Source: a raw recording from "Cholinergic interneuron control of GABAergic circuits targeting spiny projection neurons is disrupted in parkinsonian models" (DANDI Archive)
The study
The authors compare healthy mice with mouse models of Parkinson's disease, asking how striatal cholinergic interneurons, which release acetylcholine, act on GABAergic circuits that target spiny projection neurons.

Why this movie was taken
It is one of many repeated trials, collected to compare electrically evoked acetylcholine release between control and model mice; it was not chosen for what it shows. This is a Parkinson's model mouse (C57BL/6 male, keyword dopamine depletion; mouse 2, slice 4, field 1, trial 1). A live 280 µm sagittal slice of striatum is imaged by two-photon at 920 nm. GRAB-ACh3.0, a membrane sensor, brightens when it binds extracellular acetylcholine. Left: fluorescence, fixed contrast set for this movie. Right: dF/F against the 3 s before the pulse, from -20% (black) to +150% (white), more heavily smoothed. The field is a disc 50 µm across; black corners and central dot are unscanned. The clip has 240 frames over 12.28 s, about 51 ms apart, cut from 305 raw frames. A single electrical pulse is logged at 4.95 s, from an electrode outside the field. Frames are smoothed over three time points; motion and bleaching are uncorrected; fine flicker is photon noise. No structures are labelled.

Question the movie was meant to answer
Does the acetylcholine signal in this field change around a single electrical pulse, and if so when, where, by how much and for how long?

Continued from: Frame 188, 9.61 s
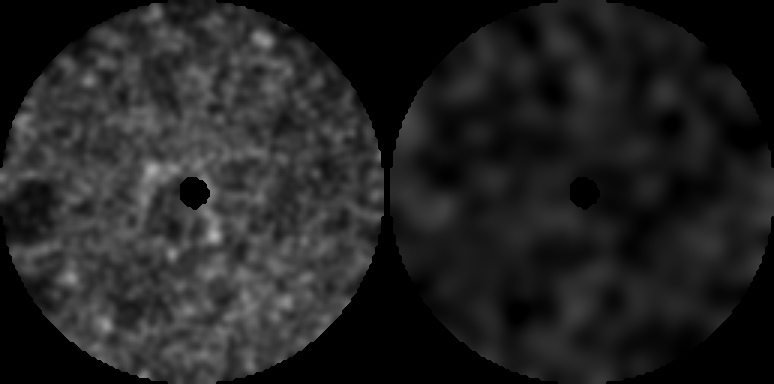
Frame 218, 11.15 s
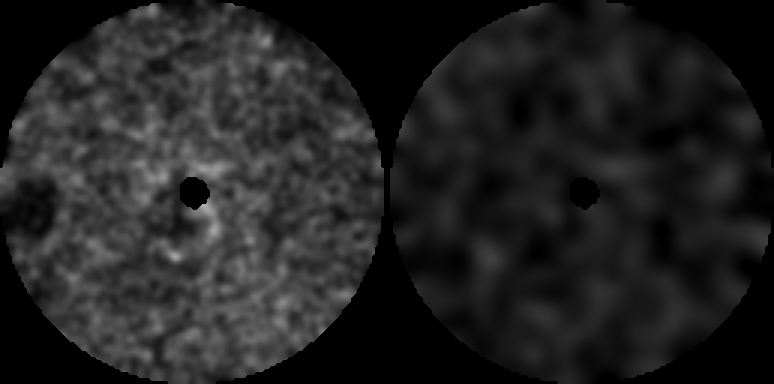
Acetylcholine around these processes remains near its pre-pulse level through about 6.2 s after the pulse, with no delayed release. Sensor dF/F stays about 3% below zero, and its weak patches rearrange without growing together or fading as a release event should. The slight deficit now shows no clear trend, so it remains compatible with bleaching or baseline error.

A steady sensor signal shows that the evoked transmitter has been cleared, but not that the cholinergic terminals can release as much again. In other work, muscarinic autoreceptors on these terminals curb release (PMC11865219), and they may be weakened after dopamine loss (PMC11578179); only another pulse could test recovery here.

The dim profile beside the centre dips to nearly -20% at 10.48 s and recovers, as few photons would allow. It again has a curved bright margin at 11.15 s, without a matching dF/F rise. Different parts of that margin stand out at different moments, probably through noise, but its repeated position still favours membrane around a soma or large dendrite.

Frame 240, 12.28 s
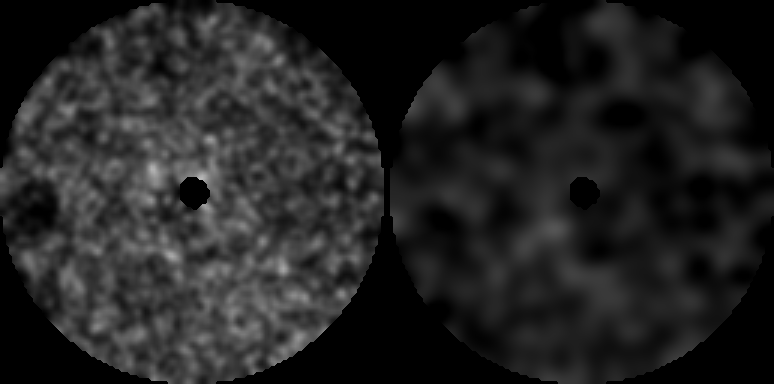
Acetylcholine around these processes stays near its pre-pulse level to the end, about 7.3 s after the pulse, with no delayed release. Sensor dF/F remains about 3% below zero, and patches such as the one at the rim at 11.92 s do not grow into a broad rise. The small deficit still fits bleaching or baseline error.

At 12.28 s the profile beside the centre loses definition and a patch of roughly 20-35% appears over it. The final image is noisier than those before it, and the same sensor-poor place has dipped to about -20% at other moments, so few photons explain both better than acetylcholine.

One pulse therefore evoked one nearly field-wide bout, averaging about 85% at its peak within about 100 ms, halving in about 0.25 s and ending within 1-1.5 s. Axons here can still release acetylcholine strongly in this Parkinson's model; whether dopamine loss has altered that release needs control mice and repeated trials.

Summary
Cholinergic interneuron axons branch densely through striatal neuropil. Released acetylcholine is hydrolysed by acetylcholinesterase, and GRAB-ACh3.0 reports the balance, delayed by its own unbinding. Before the pulse, the signal stayed near baseline apart from one broad lift that peaked at about 15% at 0.46 s and decayed over about half a second. It was about ten times the flicker of the field average, so it was not photon noise, but its cause is open. A broad rise appeared at 4.88 s, probably because three-point averaging leaked the response logged at 4.95 s into earlier images. Acetylcholine signalling then climbed across nearly all the neuropil, to about 85-105% at the centre and 70-100% at the rim by 5.04 s. This suggests that many overlapping axons released almost together; the early centre-to-rim lag came from scan order, since other recordings of the study show it too. Signal halved by about 5.3 s, was 5-15% at 5.96 s and reached baseline by about 6.5 s, following one exponential with a time constant near 0.4 s. Another slice of this mouse decayed in about 0.2 s, so sensor unbinding alone probably does not set this rate. No second field-wide bout followed through 12.28 s, only a slow slide of about 3% that fits bleaching. Two sensor-poor profiles, one at the edge and one beside the centre, brightened little.

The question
Yes: acetylcholine signalling rises around the pulse, and this movie answers clearly for this field and trial. The rise is first visible at 4.88 s, steep at 4.93-4.98 s, and peaks at about 85% dF/F averaged over the field at 5.04 s, with patches above 130%. It covers nearly all the neuropil, least in the sensor-poor profiles. It falls through 5.14-5.34 s, halves in about 0.25 s and ends within 1-1.5 s (5.96-6.53 s). Exact onset and peak height are only partly answered, because averaging blurs them and bleaching is uncorrected. Absolute acetylcholine, the axons' identity and any effect of dopamine loss cannot be read from one trial.

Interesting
1. Neuropil beside the centre held at 70-75% from 5.24 to 5.39 s while the field fell from about 50% to under 40%. It was still at 45-55% at 5.65 s and nearly rejoined the field by 5.96 s. Noise and sideways drift do not explain this; slower local clearance, a little further local release or a different sensor response could. Confidence that the difference is real in this trial is moderate, and in its cause low. Repeated trials, an acetylcholinesterase inhibitor and puffed acetylcholine would test this.

2. The broad lift at 0.46 s could be synchronous spontaneous interneuron firing, which dopamine loss might alter. I am fairly sure the brightening is real, but not of its cause: it never returned, and several other recordings show a smaller bump of 2-5% in their first 0.4 s, so starting the scan may contribute. Longer unstimulated recordings, tetrodotoxin and a binding-dead sensor would test it.

3. No clear dip below baseline followed the transient. Interneurons may not have paused, as reported in parkinsonian animals (PMC12187130), or resting acetylcholine may be too low for a pause to show. I am fairly sure that no large dip occurred, but not why; the transient's tail could hide a brief one. Interneuron recordings during imaging, plus a muscarinic antagonist that blocks the sensor to reveal resting tone, would separate these.

